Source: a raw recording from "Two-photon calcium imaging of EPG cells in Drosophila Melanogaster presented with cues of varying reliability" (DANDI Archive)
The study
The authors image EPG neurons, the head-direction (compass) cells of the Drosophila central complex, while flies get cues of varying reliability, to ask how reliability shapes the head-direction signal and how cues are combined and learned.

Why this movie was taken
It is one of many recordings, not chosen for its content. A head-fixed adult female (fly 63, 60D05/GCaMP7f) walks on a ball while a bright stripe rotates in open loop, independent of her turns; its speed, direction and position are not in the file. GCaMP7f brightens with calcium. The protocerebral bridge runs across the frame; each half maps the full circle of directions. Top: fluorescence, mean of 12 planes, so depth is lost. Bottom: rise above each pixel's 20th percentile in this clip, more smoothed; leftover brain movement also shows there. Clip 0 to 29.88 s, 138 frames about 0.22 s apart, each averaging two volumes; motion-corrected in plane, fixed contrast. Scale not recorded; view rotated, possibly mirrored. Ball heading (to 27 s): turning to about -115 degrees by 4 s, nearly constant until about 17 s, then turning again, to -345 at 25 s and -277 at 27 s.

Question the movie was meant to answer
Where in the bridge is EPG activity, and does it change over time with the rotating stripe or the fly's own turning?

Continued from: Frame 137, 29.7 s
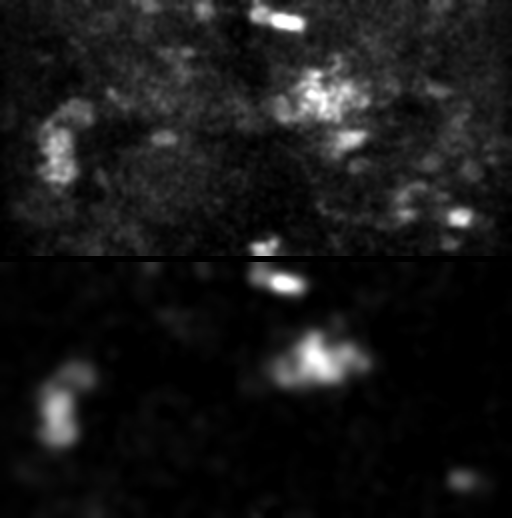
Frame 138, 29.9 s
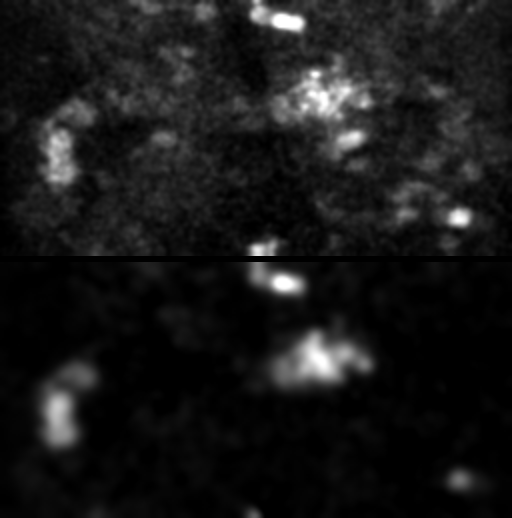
The EPG bump is essentially holding its place, still leaning forward after the small shift I described at 29.7 s. In the arching half, the core, both flanks and the bump's width keep the same GCaMP7f level. In the opposite half, the far outer patch, its neighbour and the weaker glomerulus at the bend stay active together. These differences over one 0.2 s step are no larger than frame-to-frame flicker, so they neither extend nor reverse the rotation. That both copies persist suggests that recurrent excitation is still sustaining an intact bump, although GCaMP7f decay is too slow to rule out a very recent drop in firing.

Across the clip, the bump moved both while her heading was nearly constant and while she turned, sometimes against her net turn. Her turning alone therefore cannot account for it; the stripe probably contributed, but without its position, spontaneous drift cannot be excluded.

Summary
EPG neurons hold the fly's heading as a bump of activity around the ellipsoid body ring, and their axons copy it into both halves of the protocerebral bridge. From other work, local excitation and broad inhibition maintain the bump, while turning and visual inputs move it. Here the bump strengthened until about 2 s, then edged forward (outward in the arching half, inward in the other) from 2.4 to 5.2 s. It stalled and faded by 8.5 s, then re-formed around the ring by 10.7 s, at about a third of its earlier strength. With her heading nearly constant, it moved on and then jumped two to three glomeruli at 15.5 to 15.9 s, returning near its starting glomeruli. As turning resumed it grew, nearly doubling from 17.9 to 18.3 s, held, and moved slightly forward again by 20.9 s. It then slid back from 22 s, dispersed at 25.3 s and re-formed three to four glomeruli farther back by 25.7 to 26.4 s. It held there until about 28.8 s before edging forward.

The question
The movie partly answers it. EPG activity usually occupies a few adjoining glomeruli in each half-bridge, at different places along the two arms, and it clearly changes over time. Compare the patches at 17.9 s with those at 29.9 s, when activity lies at the arching half's inner end and the opposite half's outer bend.

Her turning does not set the bump's position. While her heading was constant from about 4 to 17 s, the bump went most of the way around the ring, roughly 24 degrees per second on average. While she turned about 230 degrees from 17 to 25 s, it stayed within about one glomerulus and slid back from 22 to 23.6 s against her turn. The stripe is the likely contributor during stillness: in another open-loop recording of this fly, and in one of fly 64, the bump also circled repeatedly in one direction while the fly was not turning. Without the stripe's position, tracking cannot be shown directly and drift cannot be excluded here. Depth shifts limit amplitude readings, though they would not readily produce the matched moves in both halves.

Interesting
First, the bump seems to move in two ways: by smooth handover (20.1 to 20.9 s) and through a trough of weak or dispersed activity (8.5 s, 15.7 s, 25.3 s). All the troughs fall between the same two favoured stretches of the ring, and this fly's other recording shows quick crossings there too. Competition between conflicting inputs, or uneven sampling of some glomeruli, could cause this. I am moderately confident in the pattern but not in its cause. Controlled stripe jumps of different sizes, imaged in the ellipsoid body, would test it.

Second, bump strength largely goes with turning: it averages less than half as much at constant heading as during turns, and this fly's other recording shows the same. Yet it grew in the first second, before she turned, and partly recovered by 11.3 s without a turn. Visual drive, forward walking or arousal could supply the rest. My confidence is moderate, because position and depth also affect amplitude. A calcium-insensitive marker, compared in stripe and darkness trials, would help.

Third, one compact off-bridge spot near the midline brightens on both visits of the bump to the arching half's inner end (about 9 to 15 s and after 25.3 s) and dims between them, so it is probably a cell body or neurite of EPG cells tuned to that wedge. Confidence is moderate. The hooked structure does not follow bump position this way. Tracing single labelled cells and correlating their signals with bump position over many rotations would test it.

